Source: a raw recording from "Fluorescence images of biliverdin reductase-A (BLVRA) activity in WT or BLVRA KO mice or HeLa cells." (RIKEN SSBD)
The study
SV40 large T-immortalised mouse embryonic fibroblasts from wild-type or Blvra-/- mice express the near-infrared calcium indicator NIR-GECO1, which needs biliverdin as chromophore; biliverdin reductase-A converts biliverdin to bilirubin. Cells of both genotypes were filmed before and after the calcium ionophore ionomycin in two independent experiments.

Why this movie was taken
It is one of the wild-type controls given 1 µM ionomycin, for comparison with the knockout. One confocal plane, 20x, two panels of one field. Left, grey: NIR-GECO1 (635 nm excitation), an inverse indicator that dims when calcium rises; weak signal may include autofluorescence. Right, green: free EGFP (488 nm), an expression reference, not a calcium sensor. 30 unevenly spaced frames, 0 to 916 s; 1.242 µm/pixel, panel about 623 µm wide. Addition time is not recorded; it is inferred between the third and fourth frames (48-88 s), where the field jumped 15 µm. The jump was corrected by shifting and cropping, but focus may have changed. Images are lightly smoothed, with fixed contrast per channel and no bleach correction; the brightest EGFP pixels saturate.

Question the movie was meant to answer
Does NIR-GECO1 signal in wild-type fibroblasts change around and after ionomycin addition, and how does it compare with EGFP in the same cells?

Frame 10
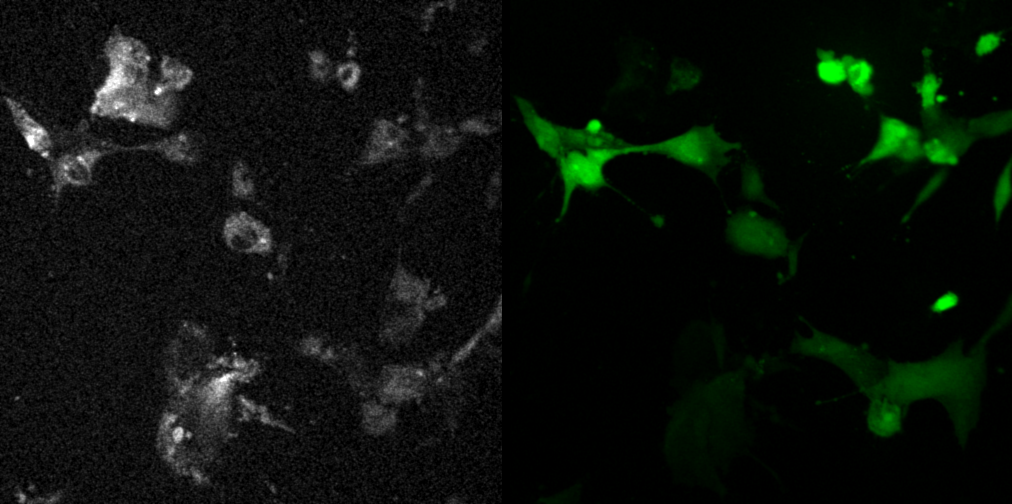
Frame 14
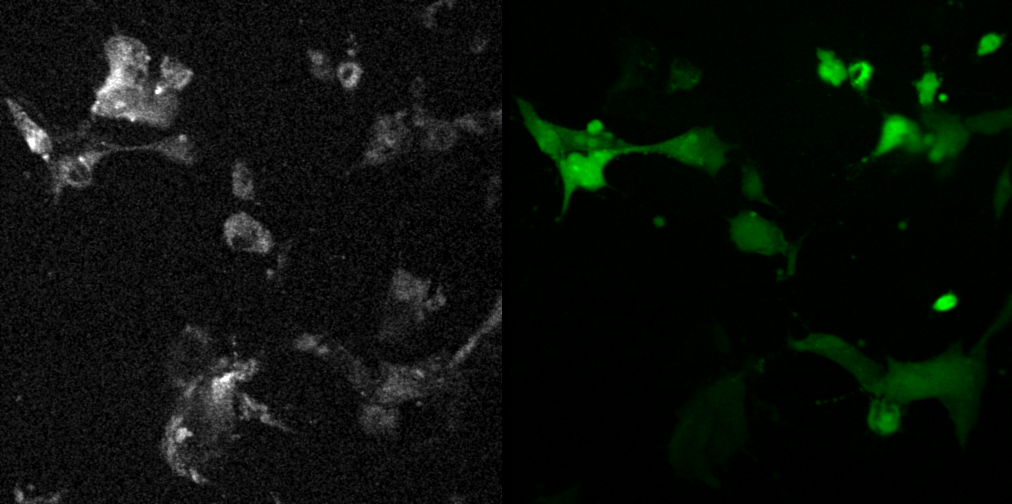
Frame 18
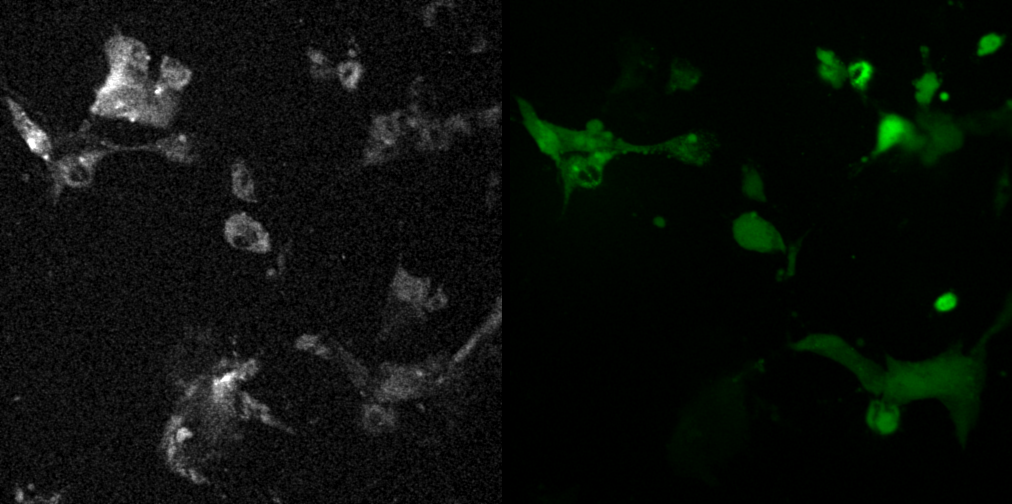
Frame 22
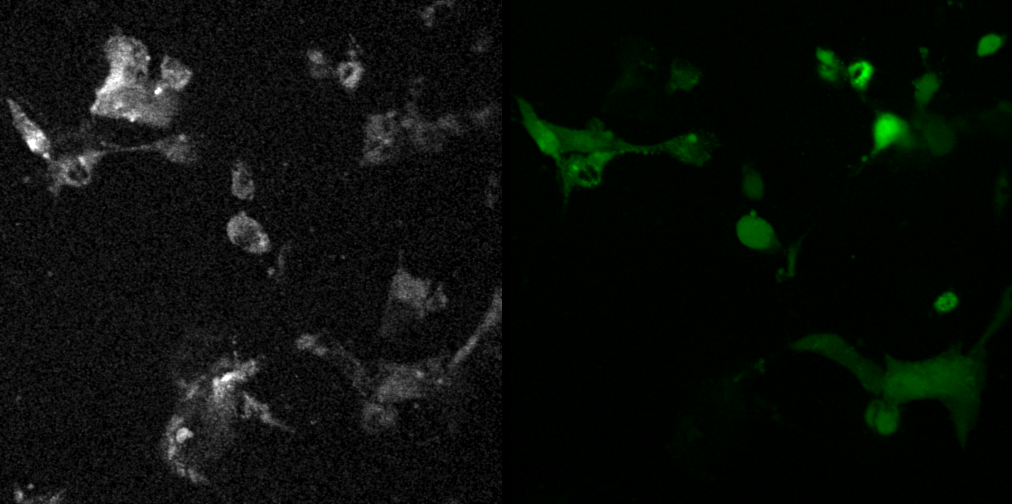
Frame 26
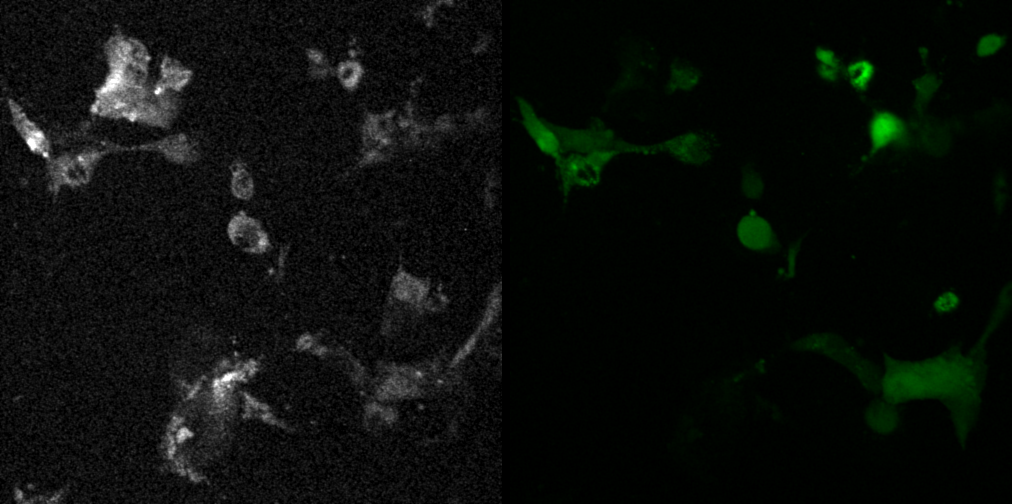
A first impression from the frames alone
The fan-ended process loses EGFP about 90 s before the body it is joined to. Seen: the fan's smooth lamella fades mostly between 411 and 442 s and leaves granules. The branched body, well over 100 µm away along the neck, stays bright through 474 s and empties at 505-537 s. Established: free EGFP diffuses quickly in cytoplasm, although a long thin neck slows exchange. Inference: the neck was closed or strongly restrictive, isolating the damaged end, or the fan is a second cell meeting the first. The body's later abrupt loss looks like a separate failure rather than slow drainage through the fan.

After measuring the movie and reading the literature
One cell's far end leaks before its body
In one fibroblast dosed with a calcium ionophore, the far end of a long process lost its green protein about 95 seconds before the main body did, a delay that slow diffusion along a thin neck could explain, although these images cannot tell whether that neck was open or closed at the body.

Ionomycin drives calcium into these fibroblasts, and minutes later many lose free EGFP, a sign that the membrane no longer holds protein. What could not be settled comes first. Whether the neck of this cell was open, and whether its two ends are one cell, needs photobleaching, nuclear staining and a z-stack, which these files cannot give. The only available test, fitting diffusion models, slightly favoured a neck closed at the body in 8 of 8 matched comparisons.

What is seen is a time order in one cell. The fan's EGFP fell from 0.94 to 0.08 of its earlier level between 353 and 488 s, while the body still held 0.79 at 488 s and then collapsed to 0.05 by 548 s. Half-loss differs by about 95 s. Neighbours were steady, fan NIR did not change and the measured nucleus box was never saturated. A clear EGFP cloud appeared beside the body at 520-548 s. A fainter rise near the fan peaked at 457 s, but farther shells rose almost as much, so it is weaker support. The first reader was right that the body failed separately: its loss sped up about tenfold.

The reader's sealed neck is not required. At an assumed 25 µm²/s, a neck of this line density would carry away only 1-3% of the body's EGFP in 100 s (arithmetic on). The body actually lost about 20%, so it leaked otherwise or changed shape. After floor subtraction the neck slopes smoothly from 0.76 to 0.06 at 488 s, and the flat stretch predicted by body-end closure is absent. Yet an open model overpredicts EGFP in mid-neck, and before subtraction some slope remains after the body has emptied. A leak creeping back along the membrane also fits.

Processing is unlikely to create the time order: a translation, 0.7-pixel smoothing and fixed contrast act alike on both ends, and gamma was reversed. But one plane, 8-bit display values and an overlapping lamella could distort the neck profile, the line density and hence the fits.

A strict repeat was found in 0 of 4 other movies, with loose analogues in 2. One spread KO1 cell without a neck lost EGFP from both ends together. The passages read of the source paper, found by search, report the NIR-GECO1 fall 1 min after ionomycin and no EGFP leakage. The nearest opened paper on release from dying cells is PMC10987646. What is left as new is one example of one end of a fibroblast leaking first, cause unknown.

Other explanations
1. Closure or strong restriction at the body end of the neck (about 20%). For: lower rmse in 8 of 8 matched fits: without leak 0.104 v 0.140, 0.089 v 0.107, 0.101 v 0.138, 0.087 v 0.104; with leak 0.088 v 0.102, 0.082 v 0.092, 0.085 v 0.101, 0.079 v 0.089. Against: it predicts a drop at the junction and a flat stretch beyond (0.58, 0.57, 0.48, or 0.37, 0.35, 0.29 at f16); observed 0.74, 0.56, 0.42, or 0.61, 0.44, 0.23. No pinch-off is visible (FWHM 5-7.5 µm at the narrowest), though resolution is limited.

2. Closure at the fan end (below 5%). rmse 0.42-0.48 without leak, 0.15 at best with leak and D=3.

3. Fan is a separate cell (about 20%). Against: no dark nuclear hole in its NIR, unlike the body and round cell. For: no nuclear stain, and the fan could instead belong to the overlapping upper lamella, which keeps EGFP until about 600 s.

4. A leak moving back along the membrane, fan to neck to body (about 20%, can co-exist with an open neck). For: adding neck leak improves open fits to 0.09-0.10 and the mid-neck is lower than no-leak predictions.

5. Body drained through the fan (below 5%). Against: tenfold acceleration and body cloud after the fan is nearly empty.

6. Bleaching, focus, drift or saturation as the cause of the time order (below 3%). Against: steady neighbours, steady fan NIR, no saturation in the body nucleus box.

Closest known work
Nearest opened: PMC10987646 (passages), NINJ1-dependent loss of membrane integrity and release of cell contents, including loaded dextran, in ferroptosis. Same: cytosolic contents leave dying cells. Differs: stimulus, cell types, and the passages read do not time two lobes of one cell. Left as new: only the time order within one ionomycin-treated fibroblast, with mechanism unknown.
PMC10511041 (opened, passages): same dataset and treatment; early calcium response only.
PMC3158749 (opened, passages): diffusion of free EYFP in fibroblast-like and HeLa cells; simulations at D = 25 µm²/s; no membrane rupture.
PMC11263330 (opened, passages): GFP diffusion in smooth muscle cells; no value for D was recovered from the passages.
Not opened: PMC10380776, calcium and NINJ1-linked rupture in acinar cells; PMC4019874 and PMC4255500, diffusive resistance of dendritic spine necks; PMC4197445, brief dye leak and repair in wounded Dictyostelium.

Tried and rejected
Sealed neck as a NECESSARY explanation of the delay: rejected, since diffusion through the neck's image-derived line density would remove only a few per cent of the body's EGFP. Proof of an OPEN neck: also rejected, since body-end closure fitted better in 8 of 8 matched comparisons. Body draining through the fan: rejected. D from the body's slow loss: about 95-185 µm²/s, implausibly high, so not used. Fan cloud as strong proof of local release: downgraded, since the farther shell rose nearly as much. NIR nuclear check of the fan: no hole, not decisive. WT3 and KO1 as true repeats: not accepted. Searches for local rupture with a surviving remote body gave no direct match; a limited search.

